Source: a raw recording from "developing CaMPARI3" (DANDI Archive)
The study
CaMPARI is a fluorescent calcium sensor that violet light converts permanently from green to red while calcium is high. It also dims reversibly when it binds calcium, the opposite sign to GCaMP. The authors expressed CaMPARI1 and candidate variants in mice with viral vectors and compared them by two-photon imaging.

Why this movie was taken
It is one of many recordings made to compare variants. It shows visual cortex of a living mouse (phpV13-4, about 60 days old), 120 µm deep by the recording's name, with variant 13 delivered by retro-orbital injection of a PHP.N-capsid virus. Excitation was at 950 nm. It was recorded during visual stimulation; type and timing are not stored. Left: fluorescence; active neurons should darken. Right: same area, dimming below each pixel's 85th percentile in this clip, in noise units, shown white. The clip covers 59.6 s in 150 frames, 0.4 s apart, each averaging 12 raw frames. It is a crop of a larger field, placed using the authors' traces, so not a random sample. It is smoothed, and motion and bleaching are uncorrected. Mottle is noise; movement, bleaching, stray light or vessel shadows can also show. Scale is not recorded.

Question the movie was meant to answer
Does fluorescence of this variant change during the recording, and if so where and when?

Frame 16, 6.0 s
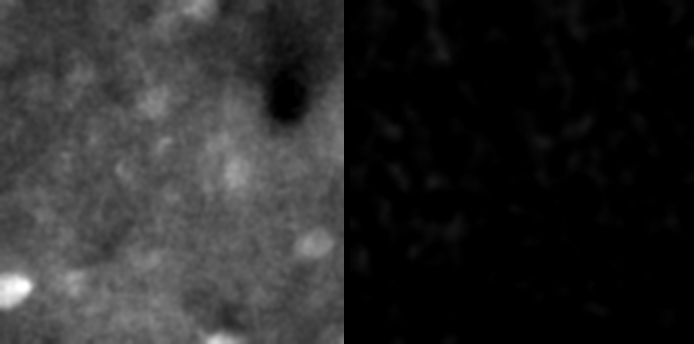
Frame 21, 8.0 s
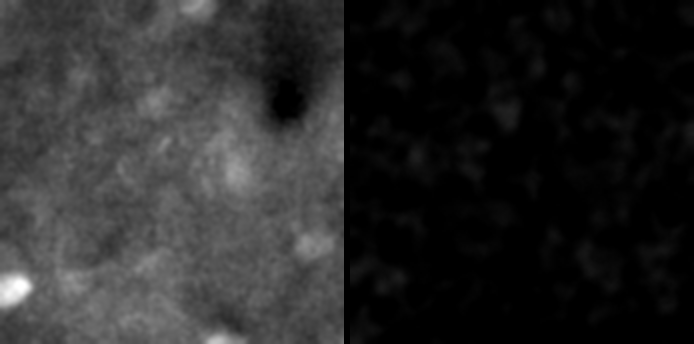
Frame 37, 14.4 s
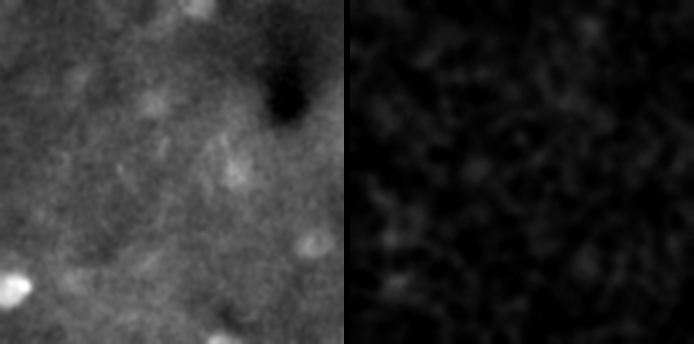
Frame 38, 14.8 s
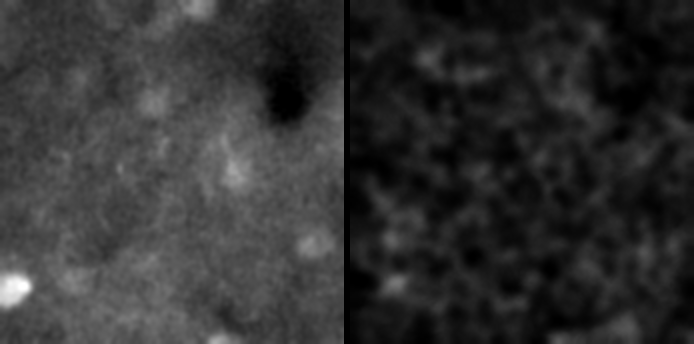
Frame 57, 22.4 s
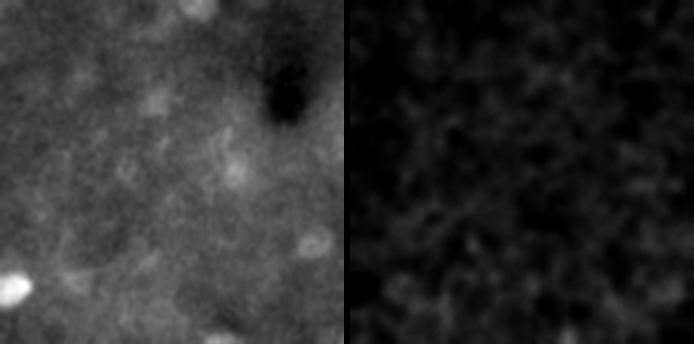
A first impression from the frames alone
Neuropil dims on an eight-second rhythm, and successive cycles differ in depth and place. Seen: shared dimming begins near 6, 14, 22, 30, 38, 46 and 54 s and recovers each time. Measured in the notes, the cycle near 6 s is weakest (about 2%) and the one near 30 s is about 4%, while the others reach 7-8%. The pattern also varies: the first favours the upper and left field, 30-34 s the lower field, and 56 s the lower right. Established: mouse visual cortical neuropil responds reliably to gratings. Inference: a periodic stimulus is likely, and the differences could mean each cycle carried a different direction or position, so that the clip holds coarse tuning. Brain-state fluctuation is the rival for the amplitudes but does not easily explain such a regular period.

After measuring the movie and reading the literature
Cortex dims every eight seconds with visual stimulus
In three of six recordings the background tissue of mouse visual cortex darkens on an eight-second clock, most probably because moving stripes came on every eight seconds; the claimed differences in place between cycles are no larger than ordinary fluctuation.

Two limits come first. The stimulus log, full recording and uncropped field were not available, so stimulus and direction are inferred. And the claim that cycles differ in place came out against.

Mouse visual cortex answers moving gratings in cell bodies and in the felt of axons and dendrites between them. A sensor that darkens with calcium should show the whole field darkening when a grating comes on. That is what is seen here. With cells masked, the neuropil falls by 4-8% in each of seven slots and recovers. Six of seven detected falls lie exactly 240 raw frames, 8.0 s, apart. Movement and focus do not explain it.

Is it a stimulus or a brain rhythm? Counted from the start of each recording, the falls share a clock phase with 2 of 5 other movies: 6 of 7 falls in a variant-17 mouse and 3 of 6 in the same mouse at 80 um, and both rank first of 60 phases at the phase the main movie predicts. Corrected for choosing the best three movies, p is 0.010; counting falls over all six, 20 of 40, p is 0.023. Against: coherence over all six is not significant (p 0.33), variant 18 is ambiguous, and variants 11 and 12 do not follow the clock.

A closely matching CaMPARI paper, probably from the same group, describes eight directions, 4 s grating, 4 or 8 s gray, five repeats, at 950 nm and 30 Hz. Forty 8 s slots make 9600 of 9640 frames. That this file used it is inference.

The cause is not fully settled. The neuropil falls fast, lowest at about 1.2 s, as calcium would, but a bright cell dims slowly, lowest near 2.4 s, so some absorption by evoked blood flow is plausible.

The rest of the claim mostly fails. The first cycle is not a 2% dip: it reaches 4.5% near 10 s. It does not favour the upper left. One pattern carries 97% of the map variation, and what remains is as large in gray periods. Depth is unequal, but its spread is not shown to exceed that at other phases, and seven slots hold no repeat of an eight-direction set.

Processing could not make the rhythm: averaging 12 frames and 0.4 s smoothing are far shorter than 8 s. The excerpt was placed on a clear dip, which could exaggerate amplitude and favour responding movies, but would not set a common phase. The right panel's 85th-percentile baseline was not used.

Reliable grating responses of neuropil, with direction information, are in print (PMC5519560). What remains is the recovered clock.

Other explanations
1. Endogenous oscillation or anesthesia rhythm (about 5%): predicts drift and unrelated phases. Against: exact 240-frame spacing and phase shared with 2 of 5 other recordings. For: 2 movies, and all-six coherence, do not show it.
2. Focus or lateral motion (about 2%): shift SD 0.06 px, flat sharpness. A brief axial shift is less well tested.
3. Laser, detector or stimulus-light leak (about 2%): leak should brighten, and a source change should dim all structures alike with one time course; they differ. The vessel core is clipped at the display floor and is uninformative.
4. Stimulus-evoked blood-volume absorption (main cause about 15%; as a partial contribution about 50%): also dark and stimulus locked, which leaves the stimulus-locking claim intact. For: the bright cell's slower 4.4% dip, lowest near 2.4 s. Against as main cause of the fast fall: neuropil is at -4.4% by about 0.4 s and lowest at about 1.2 s, and cells C and D lose 10.8 and 16.3%. No vessel diameter or calcium-insensitive reference was available.
5. Depth differences, direction versus ongoing state: undecided, about 50:50. For direction: cell A responds in slots 18 and 22 (16 and 28%, others at most 6%). Against: no excess at lag 4 among the strong local spots of all six movies (5 of 33), and between-cycle spread not above other phases.

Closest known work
Nearest: PMC5519560 (opened): V1 layer 2/3 neuropil responds strongly and reliably to gratings, is coherent to 200 um, is larger under light anesthesia, and its patches allow direction decoding. Same biology; differs in OGB/GCaMP6s (positive sign) and known stimulus. Left as new: only that a dimming CaMPARI1 variant shows it, and that the missing stimulus clock can be recovered.
PMC9871923 (opened): CaMPARI1 vs 2 in lightly anesthetized mouse V1, 950 nm, 30 Hz, 8 directions, 4 s grating plus 4 or 8 s gray, 5 repeats; fluorescence decreases during the stimulus in cells. Same sign and type of protocol; differs in variants and in not treating neuropil in the passages read.
PMC10570384 (opened): 4 s grating with 8 s gray for CaMPARI2 photoconversion, 4 s gray for jGCaMP7s dynamic recording. Same timing; other sensor.
PMC6202339 (opened): CaMPARI2 V1 responses to eight directions; neuropil treated as contamination (r = 0.6).

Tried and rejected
Period of 241 frames (9640/40): main-movie falls drift by 1 frame per cycle against it, so 240 fits better. Interleaved split-half of residual maps gave r about 0.9, but residuals are equally large in gray windows, so this is not evidence of tuning. Four-slot lag in cells as a sign of ordered directions: one cell only, not general, and the test has low power. Uncorrected 0-of-1000 shuffle for three chosen movies: replaced by selection-corrected tests, p = 0.010 and 0.023; all-six coherence not significant.

